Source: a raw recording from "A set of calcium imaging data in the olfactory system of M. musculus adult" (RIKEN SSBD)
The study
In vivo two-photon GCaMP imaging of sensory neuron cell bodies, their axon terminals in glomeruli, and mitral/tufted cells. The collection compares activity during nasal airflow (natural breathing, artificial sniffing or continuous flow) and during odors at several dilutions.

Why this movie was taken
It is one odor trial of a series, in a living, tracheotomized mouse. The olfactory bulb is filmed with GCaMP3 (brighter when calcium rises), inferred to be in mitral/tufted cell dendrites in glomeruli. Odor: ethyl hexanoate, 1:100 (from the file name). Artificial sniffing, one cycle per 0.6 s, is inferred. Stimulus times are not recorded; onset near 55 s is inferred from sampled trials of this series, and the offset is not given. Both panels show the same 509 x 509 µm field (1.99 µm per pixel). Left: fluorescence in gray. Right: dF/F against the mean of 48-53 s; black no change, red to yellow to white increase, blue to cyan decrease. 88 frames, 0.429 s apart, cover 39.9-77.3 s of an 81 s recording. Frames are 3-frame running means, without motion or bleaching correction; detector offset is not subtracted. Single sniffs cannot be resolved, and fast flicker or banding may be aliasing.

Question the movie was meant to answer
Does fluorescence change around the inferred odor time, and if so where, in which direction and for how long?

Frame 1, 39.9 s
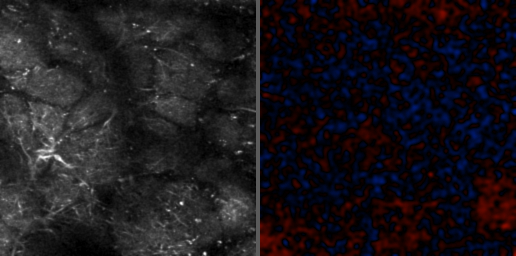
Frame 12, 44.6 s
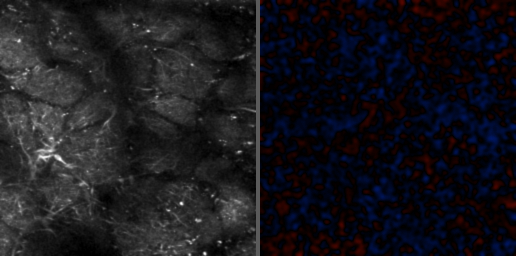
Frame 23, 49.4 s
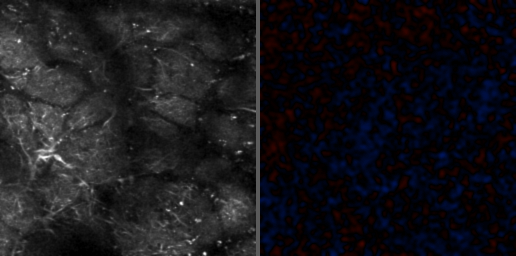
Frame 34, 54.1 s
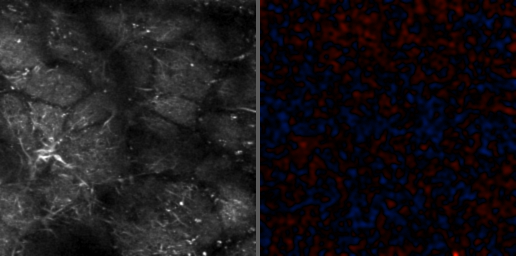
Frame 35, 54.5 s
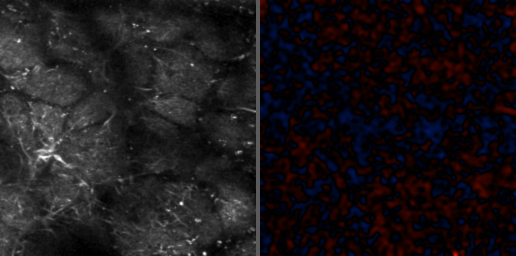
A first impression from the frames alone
The glomeruli that end below reference are largely those that fluctuated before odor. Frames: the four clearest undershoots from about 68.7 s each have a coherent pre-odor fluctuation at about the same place: compact burst at 46.3-47.2 s, lower-right rises at 39.9, 42.9 and 51.9 s, upper-edge rise at 41.6 s and dip at 50.2 s, and weak rise over the angular territory at 52.4 s. Inference: only glomeruli with ongoing calcium activity have a floor to fall to, so the undershoot may mark loss of spontaneous or airflow-driven input. Pre-odor variability could predict after-odor suppression. The weaker fluctuations may be noise or focus shift, and a second upper-edge patch that later falls had no obvious pre-odor event.

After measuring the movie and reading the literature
Most glomeruli that dimmed had fluctuated beforehand
In one imaged field of a mouse olfactory bulb, filmed in three odor trials, three of the four glomeruli that ended dimmer than before the odor had carried a regular brightness ripple beforehand, probably one per artificial sniff, and the ripple was gone while they were dim; four other rippling glomeruli did not dim.

The first reader noted that glomeruli ending below their pre-odor level seemed to be those that had fluctuated beforehand. In counts: 4 of 25 regions end below reference in 3 of 3 trials, by about 7 to 19%. Three of the four (lower-right, compact, upper-edge) were clearly variable beforehand; angular was not (rank 17 of 25 by SD). An unbiased grid supports a moderate link (AUC 0.75 for slow variability).

A better predictor is a 0.66 Hz ripple (AUC 0.87, against 0.61 at a control frequency; 0.83-0.91 between trials). A 0.6 s sniff sampled every 0.43 s should fold to this frequency, and the phase along scan rows before odor is nearest to that reading, though not an exact match. The lower-right 'rises' are mostly peaks of this ripple. Compact also has real slower fluctuations, and its ripple is less specific.

The rule runs mainly one way. Three of four undershooters were rippling, but only three of seven rippling glomeruli undershot. Of the other four, the second upper-edge patch loses its ripple with no clear dip, and three keep rippling and stay above reference. The left-edge glomerulus falls about 8% during 62-70 s with little prior ripple. So 'only glomeruli with ongoing activity can fall' is too strong.

What is seen is coincidence: in all four undershooters, the ripple is at control level after odor, in every trial, while others still show 0.66 Hz. What is inferred is that this ripple is sniff-driven calcium activity whose loss exposes a floor. The corrected ripple, about 4-10%, is the right order for the drops. No sniff record, airflow arrest, sensory-axon movie or no-odor trial was available, so sniff origin and cause (adaptation or inhibition) are untested. A whole-field stop of airflow is unlikely.

Could the processing make this? Three-frame averaging weakens the ripple to 19% but does not create a glomerulus-specific one; slow scanning means true frequency is inferred; the uncorrected detector offset changes percentages, not signs; 48-53 s referencing cannot make 10-20% dips. Image shift at the ripple frequency is <=0.005 px, but axial motion is unmeasured. The excerpt ends at 77.3 s, so recovery is unseen.

Nearest opened paper: PMC6597857, where suppression is visible only when ongoing activity is high. PMC3578271 warns that background rate does not decide response type. What may be new is the after-odor glomerular dip with loss of ripple, in one field; the probable source paper was not opened.

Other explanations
1. Shot noise in dim areas, 0.03. Against: split-half covariance; no relation of SD to brightness (rho 0.17, p=0.42); 0.52 Hz control weak. For: 0.52 Hz at 8-px tiles is nominally significant (AUC 0.59, p=0.03).

2. Motion, focus, bleaching, 0.07. Against: 0.66 Hz image shift <=0.005 px and whole-field amplitude <=0.08%; glomerulus-shaped dips with neighbours rising. For: slow lateral drift up to 0.65 px in main, and axial motion cannot be measured here.

3. Lateral or bulbar inhibition, 0.4 as the cause of silencing. Fits selectivity and the left-edge case. Untested.

4. Receptor-side adaptation or post-excitation silence, 0.4. The corner patch, excited only 4-8% by odor, keeps its ripple (clearest in trial 8; 1.4-1.9 times its control in the other two by the a check spectrum). The lower-left part of the large glomerulus (odor peak 122-130%) keeps it, which is against a simple version. Untested; OSN axons were not imaged in this field.

5. Slow spontaneous activity rather than sniff coupling, 0.2. Compact has the largest slow SD and its off-frequency control (0.56-1.90) rivals or exceeds its 0.66 Hz amplitude in trials 7 and 8, so its ripple is less specific than lower-right's. Against: weaker predictor overall.

6. Residual odor signal confounds 'modulation kept': bright glomeruli have both. Restricting to ROI-trials below +15% or +10% still gives change-in-amplitude versus after-odor level rho 0.82 (n=36) or 0.75 (n=30), but pre-odor amplitude alone only -0.53 or -0.39.

7. Reference choice: F0 is the 48-53 s mean. Pre-odor levels outside it stay within a few percent, so it does not create 10-20% dips.

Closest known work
PMC6597857 (opened), nearest: under artificial inhalation with GCaMP6f, suppression of mitral/tufted cells is apparent only when ongoing activity is high (its Fig. 4A caption), and clean-air inhalation modulates some cells. Same principle. Differs: single cells and within-sniff suppression during odor. Left as new: the after-odor dip at glomerulus level coinciding with loss of a pre-odor ripple, in 3 glomeruli of one field.

PMC13116878 (opened): basal glomerular activity map, partly airflow-driven, allows graded decreases. Same floor idea; awake mice, Twitch-2B.

PMC3578271 (opened): background rates of ON and INHIBITED juxtaglomerular cells overlap, so background rate alone does not decide response type. Speaks against the strong form.

PMC4585128 (opened): after 30 s odor, later glomerular responses are reduced; its title attributes this to reduced peripheral input. Supports rival 4; tests later odor responses, not clean-air activity.

PMC3610170 (opened): overlapping sniff transients do not return to baseline, and glomerular signal follows sniff bursts even in clean air.

PMC11908152 (opened): suppressed mitral/tufted glomeruli; modelled interglomerular inhibition of spontaneously active inputs.

Iwata et al. 2017: not opened.

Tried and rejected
Skewness as predictor: not reproducible (rho near 0 in two of three trials). Odor peak size explaining pre-odor SD: rho -0.13, not significant. Shared bursts among undershooters: weak, -0.29 to 0.33. Dimming alone: a 10-20% loss of signal cannot give an 80-95% loss of ripple. Unequal window length (34 versus 17 frames): repeated with equal windows, same result. Threshold choice: at 0.8, 0.9 and 1.0%, modulated ROI-trials that undershoot are 10 of 29, 10 of 23 and 9 of 19. Within-glomerulus trial-to-trial link: p=0.03 by permutation, but it uses the minimum after 60 s, and lower-left in trial 7 had a high control amplitude too (1.09 versus 1.65), so treated as a hint only. Ripple frequency after odor is imprecise (best fits 0.60-0.71 Hz in 17 frames).

